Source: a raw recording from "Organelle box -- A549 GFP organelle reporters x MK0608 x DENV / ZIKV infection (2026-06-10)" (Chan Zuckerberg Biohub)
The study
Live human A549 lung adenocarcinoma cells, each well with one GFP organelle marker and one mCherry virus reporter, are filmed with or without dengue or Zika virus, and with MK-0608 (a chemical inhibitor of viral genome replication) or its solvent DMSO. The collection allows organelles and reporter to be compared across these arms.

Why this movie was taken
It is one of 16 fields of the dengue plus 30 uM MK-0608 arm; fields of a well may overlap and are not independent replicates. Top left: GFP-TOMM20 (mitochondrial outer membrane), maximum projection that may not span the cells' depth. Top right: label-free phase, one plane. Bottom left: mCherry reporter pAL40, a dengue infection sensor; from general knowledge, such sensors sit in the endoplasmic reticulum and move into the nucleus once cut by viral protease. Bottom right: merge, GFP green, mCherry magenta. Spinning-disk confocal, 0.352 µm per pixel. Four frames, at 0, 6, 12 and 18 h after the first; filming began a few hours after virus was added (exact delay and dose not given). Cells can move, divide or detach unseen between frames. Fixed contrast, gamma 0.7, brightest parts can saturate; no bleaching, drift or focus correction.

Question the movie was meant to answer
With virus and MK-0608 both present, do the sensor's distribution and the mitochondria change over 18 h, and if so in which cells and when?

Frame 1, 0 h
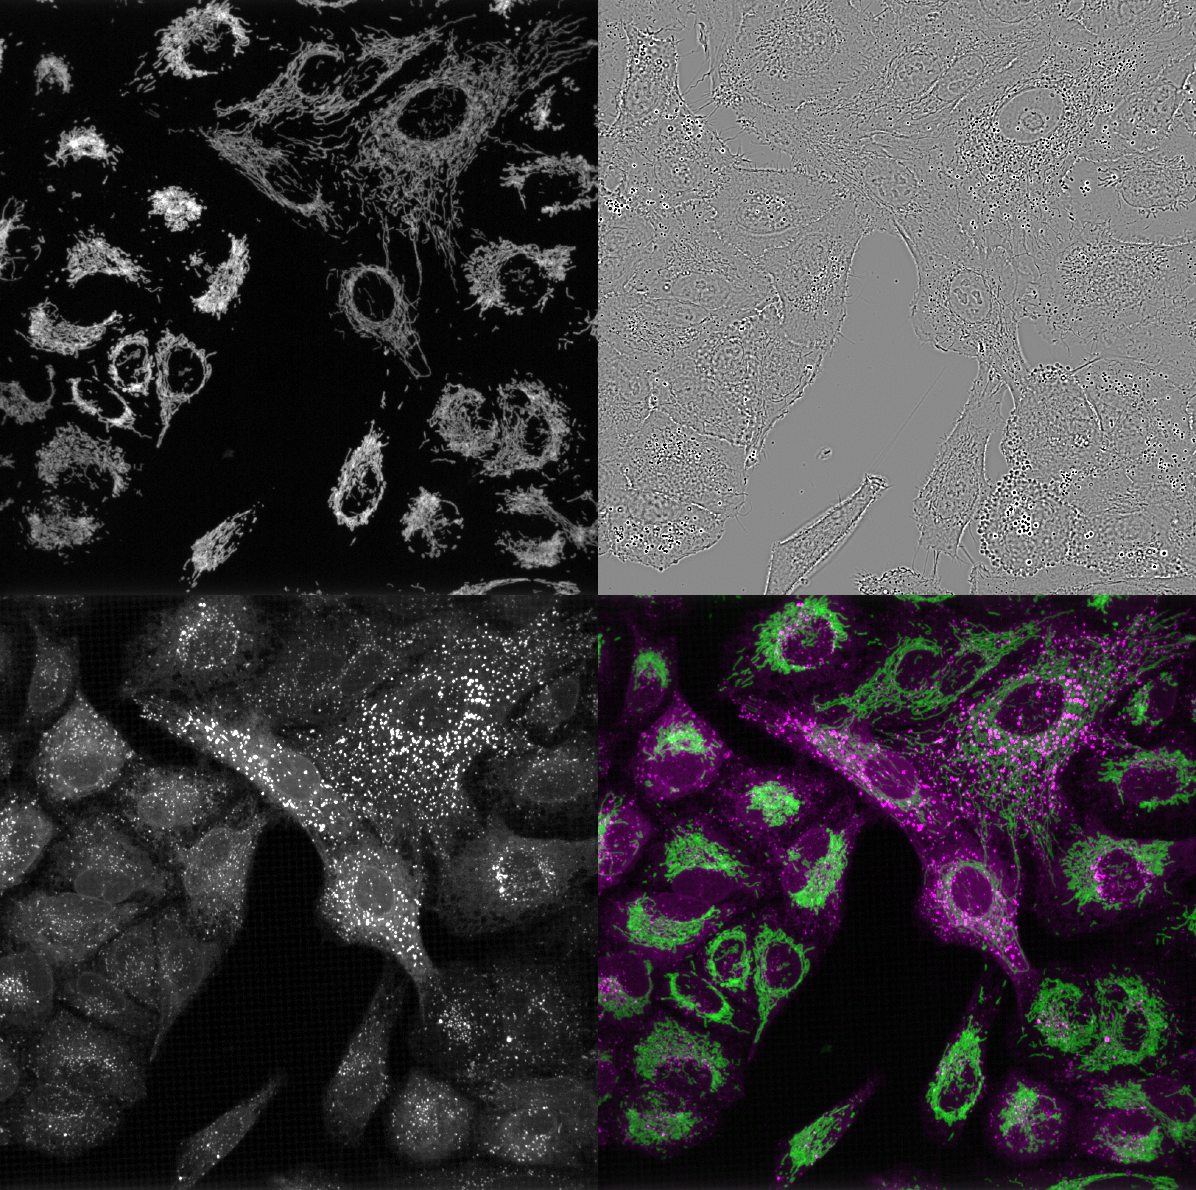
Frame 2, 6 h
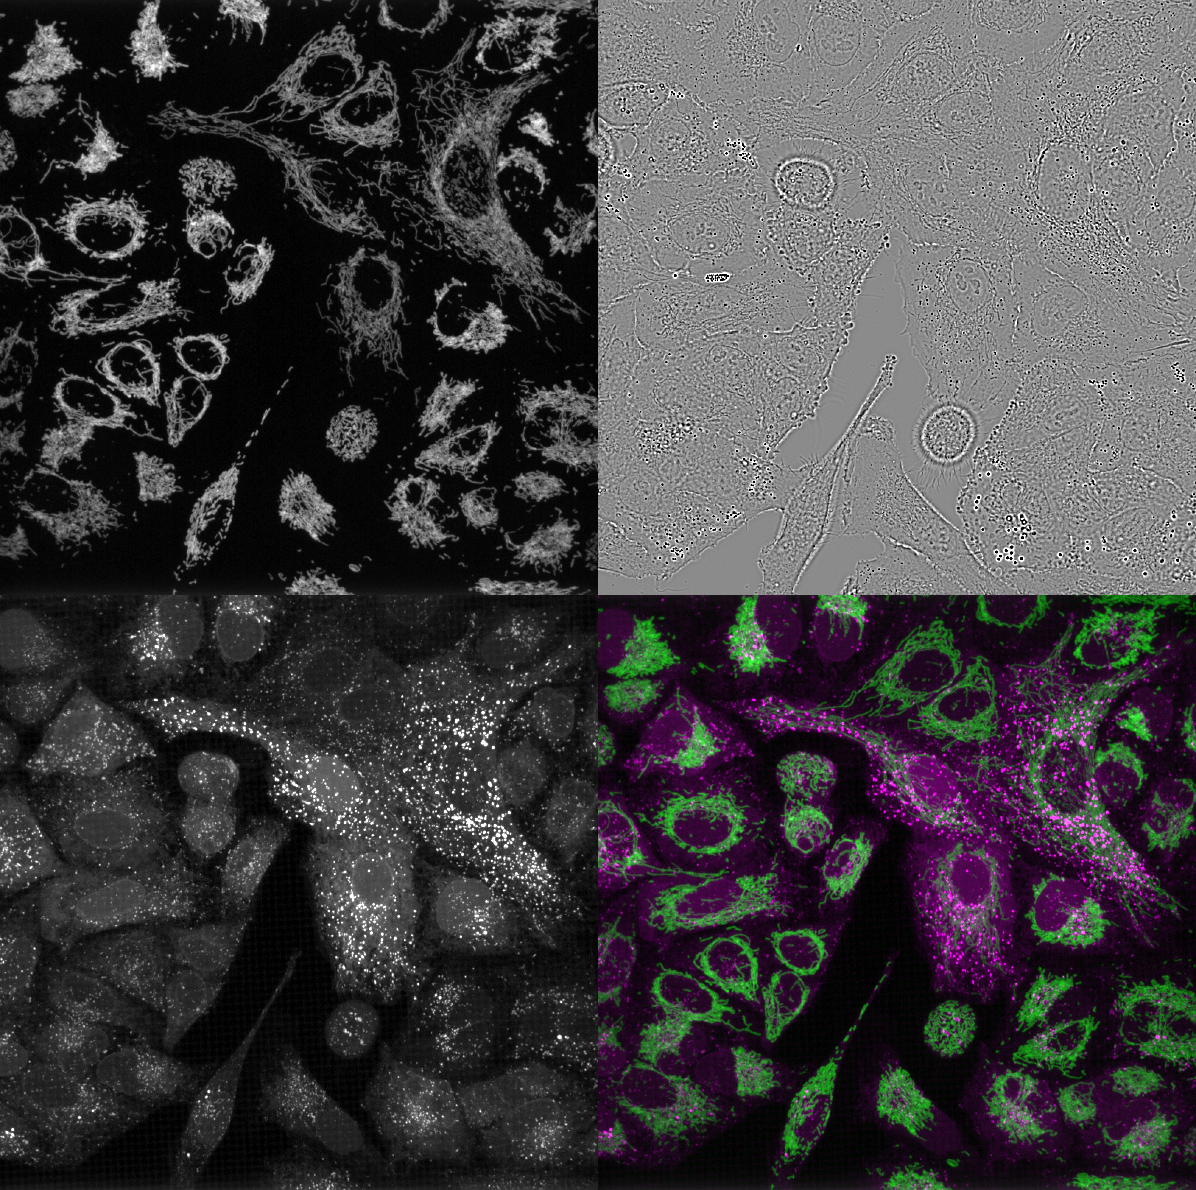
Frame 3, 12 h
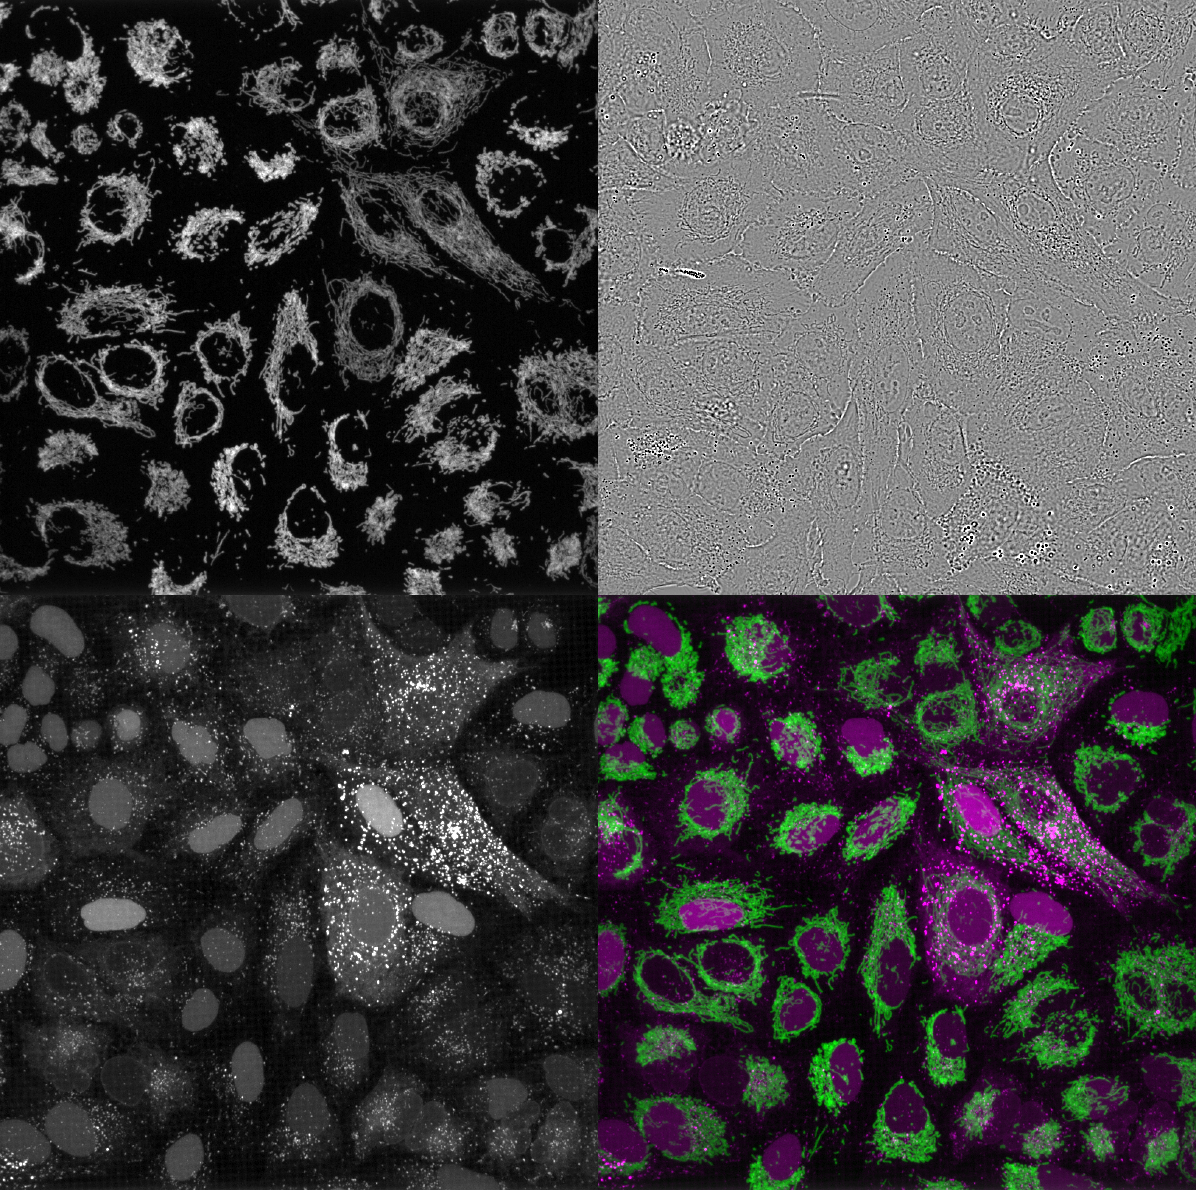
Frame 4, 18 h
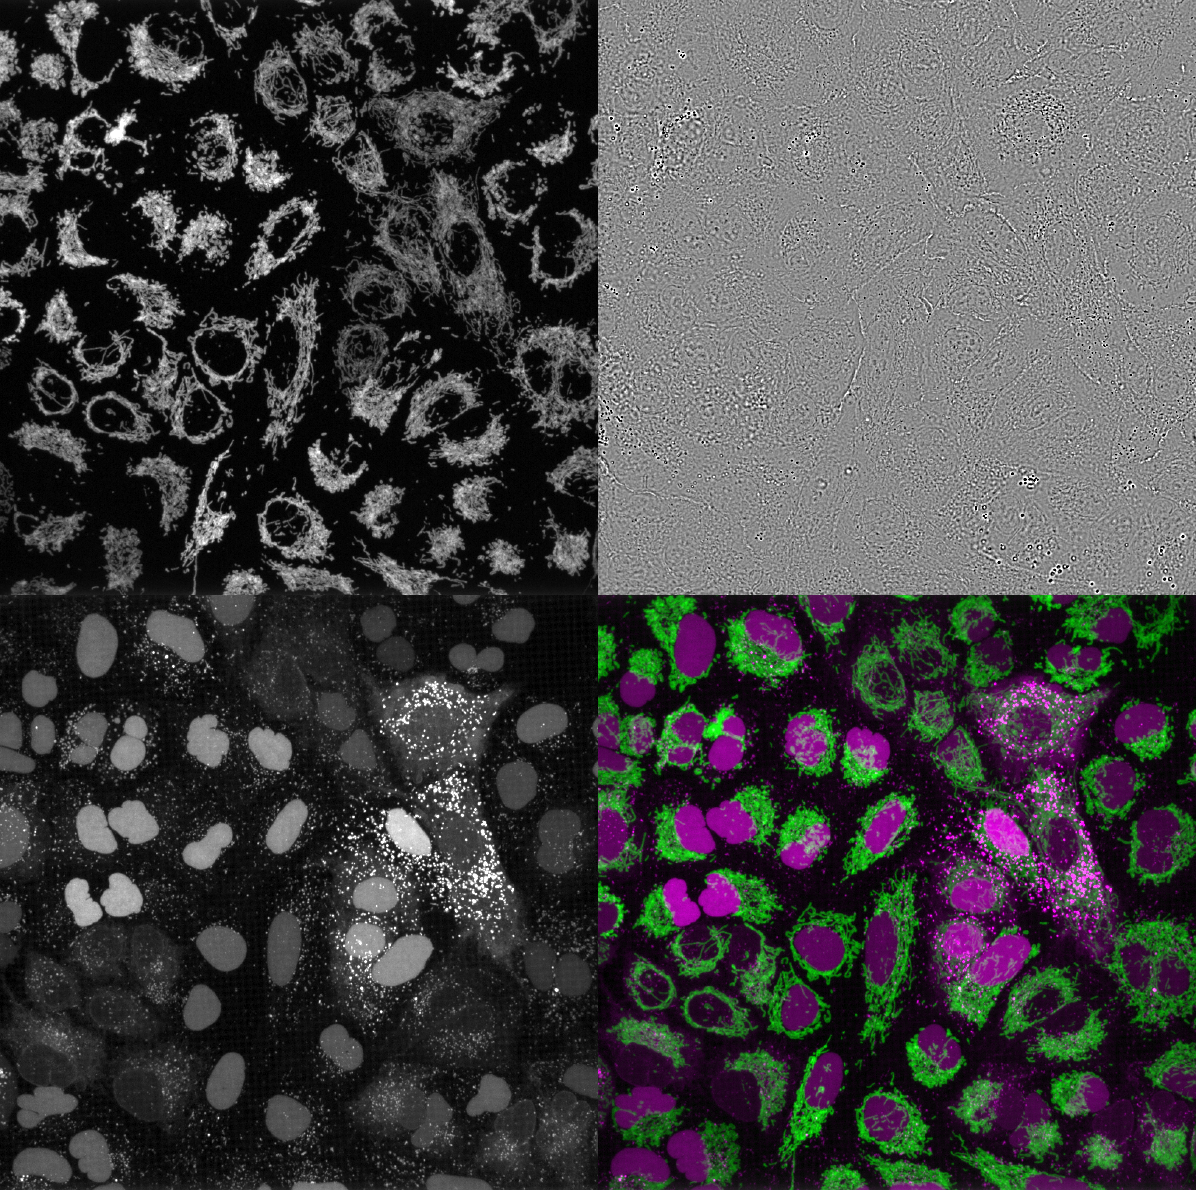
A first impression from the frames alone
The protease sensor breaks through late and strongly despite MK-0608. Seen: nuclear sensor only modestly exceeds cytoplasm at 6 h, 25 of 44 measured nuclei exceed twice their cytoplasm at 12 h, and 43 of 54 do so at 18 h with stronger ratios (counts from the earlier notes). Known: MK-0608 should block NS5 copying but leave translation of incoming genomes intact. Inference: the sensor probably integrates protease activity, because cleaved reporter accumulates in nuclei, so a small persistent protease pool could eventually switch most cells without genome amplification. Alternatives are leaky replication, drug loss or poor phosphorylation, or a lower effective virus dose. These carry different meanings: sensor positivity here may report entry and first translation, not failed inhibition.

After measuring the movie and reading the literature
Dengue protease sensor switches late despite MK-0608
In dengue-infected cells given 30 µM of the replication inhibitor MK-0608, a sensor for the viral protease had moved into 44 of 56 measured nuclei by 18 hours of filming, roughly 6-12 hours later than without the drug, while uninfected cells hardly changed; whether this means leaky virus copying or only translation of the incoming genomes was not tested.

Dengue's protease cuts this reporter from the endoplasmic reticulum and lets it enter the nucleus (design from general knowledge; an equivalent published sensor is). Does nuclear sensor under MK-0608 mean failed inhibition, or only first translation of incoming genomes? No viral RNA, dsRNA or NS3 was imaged, so these movies cannot decide; what follows is seen first, inferred second.

Seen. In the main field, nuclei with more than twice the cytoplasmic sensor rise from 9/24 at 6 h to 31/46 at 12 h and 44/56 at 18 h, matching the first reader. Twelve of 56 do not pass at 18 h, including a compact group at lower left. The second drug field behaves alike (16/33 then 35/44 objects above ratio 4). With DMSO, 27/33 nuclei in one field pass already at 6 h. Uninfected cells at 18 h do not: 2/33 with drug, 0/28 with DMSO. The shift therefore needs virus in these wells, is not made by drug or ageing, and comes later than without drug: about 6 h by nuclear counts and up to 12 h by cytoplasmic loss. Projection and shared contrast could blur the ratios but would act on all arms.

Inferred. Incomplete inhibition is the simplest account (about 0.6). The same compound reduced Zika RNA in Vero cells by only 1.7 log10 at 22 µM, with EC50 values of 1.3-20 µM by assay, so slowed rather than stopped copying at 30 µM is ordinary. Evidence against this certainty: 11 µM nearly abolished Zika antigen in the same paper, and 45 µM or more gave 3.9 log10.

The first reader's translation-only idea stays open (about 0.2). I first thought accelerating loss of cytoplasmic sensor spoke against it; after division by the uninfected drug control the main field is nearly linear (steps -0.16, -0.15, -0.16), the second only suggestive (-0.14, -0.11, -0.25), and the 6 h drop is not distinguishable from zero. That argument is withdrawn. What remains against it is the scarcity of switched nuclei at 6 h, which a slow build-up of protease could also give. A lower virus dose in the one drug well, or drug loss, cannot be excluded.

Nearest known work is the live dengue protease reporter of PMC9640912, switching from about 8 h and half-maximal about 14 h after infection, without a polymerase inhibitor in the passages read. The record has no paper. New is only the delay under MK-0608, from one well per arm: a new case of a known kind, and a caution that late sensor positivity in a drug arm needs an RNA measurement.

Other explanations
1. Protease only from incoming genomes, integrated by the sensor (first reader's reading), about 0.2. For: the drug should spare first translation (general knowledge); control-corrected cytoplasmic loss in the main field is roughly linear. Against: few switched nuclei at 6 h and then most by 18 h, which needs slow build-up or a threshold; no direct test.
2. Lower virus dose or later infection in well D2, drug weak or inert, about 0.1. For: one well per arm and dose unknown; a lower dose also delays. Against: nothing specific in these movies.
3. Drug loss or poor phosphorylation as the main cause, about 0.09. Behaves like incomplete inhibition here and cannot be separated.
4. Drug toxicity, division or sensor ageing, under 0.01. Against: uninfected+MK 2/33 nuclei >2 at 18 h, 0/44 objects >4.
5. Imaging artefact, under 0.01. Maximum projection can lay cytoplasm over nuclei and mitochondria over both, biasing N/C towards 1, and the record does not say whether mCherry is projected the same way; but all arms share the processing, and uninfected fields give median N/C near 1. Switched and unswitched cells lie in the same frame. Fixed contrast and saturation of at most 0.6% of pixels do not produce it. Opening removes puncta and not nuclei. Four frames 6 h apart mean that onset times are known only to 6 h.

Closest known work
Nearest: PMC9640912 (opened, passages): FlavER, an ER-anchored NLS reporter cut by flavivirus protease; in live dengue-infected cells nuclear signal starts about 8 h post infection, reaches half-maximum about 14 h on average (n=23), mock flat. Same: sensor principle, virus, nuclear readout. Differs: other cell lines (U2OS, Huh7 in the passages read), no polymerase inhibitor in those passages.
PMC4862633 (opened, passages): 7-deaza-2'-C-methyladenosine, the same compound as MK-0608 (identity from general knowledge), gives dose-dependent, incomplete reduction of Zika RNA in Vero cells and delays disease in mice. Differs: Zika, no live single-cell protease readout.
PMC5697845 and PMC12336820 (search results only, not opened): NS3-protease biosensor for dengue titration; protease-activity reporter determinants.
Left as new: only the live, per-cell size of the delay of a dengue protease sensor under 30 µM MK-0608 in A549 cells, from one well. No paper reporting it was found (open titles and abstracts only).

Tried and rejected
Automated N/C >2: rejected, about 50% of uninfected objects pass because of puncta clusters. Acceleration of cytoplasmic loss as evidence against translation-only: withdrawn after control correction. A delay of exactly 6 h: widened to 6-12 h, because control-corrected cytoplasm in MK at 18 h (0.53, 0.51) only reaches DMSO at 6 h (0.54, 0.64), while nuclear counts place MK at 12 h near DMSO at 6 h. Cytoplasmic mask median replaced by a mean excluding positive nuclei. Nuclear lobing was seen by eye in both infected arms and occasionally in uninfected cells, not measured, not used. No tracking over 6 h gaps, so counts are of nuclei per frame, not of cells followed.

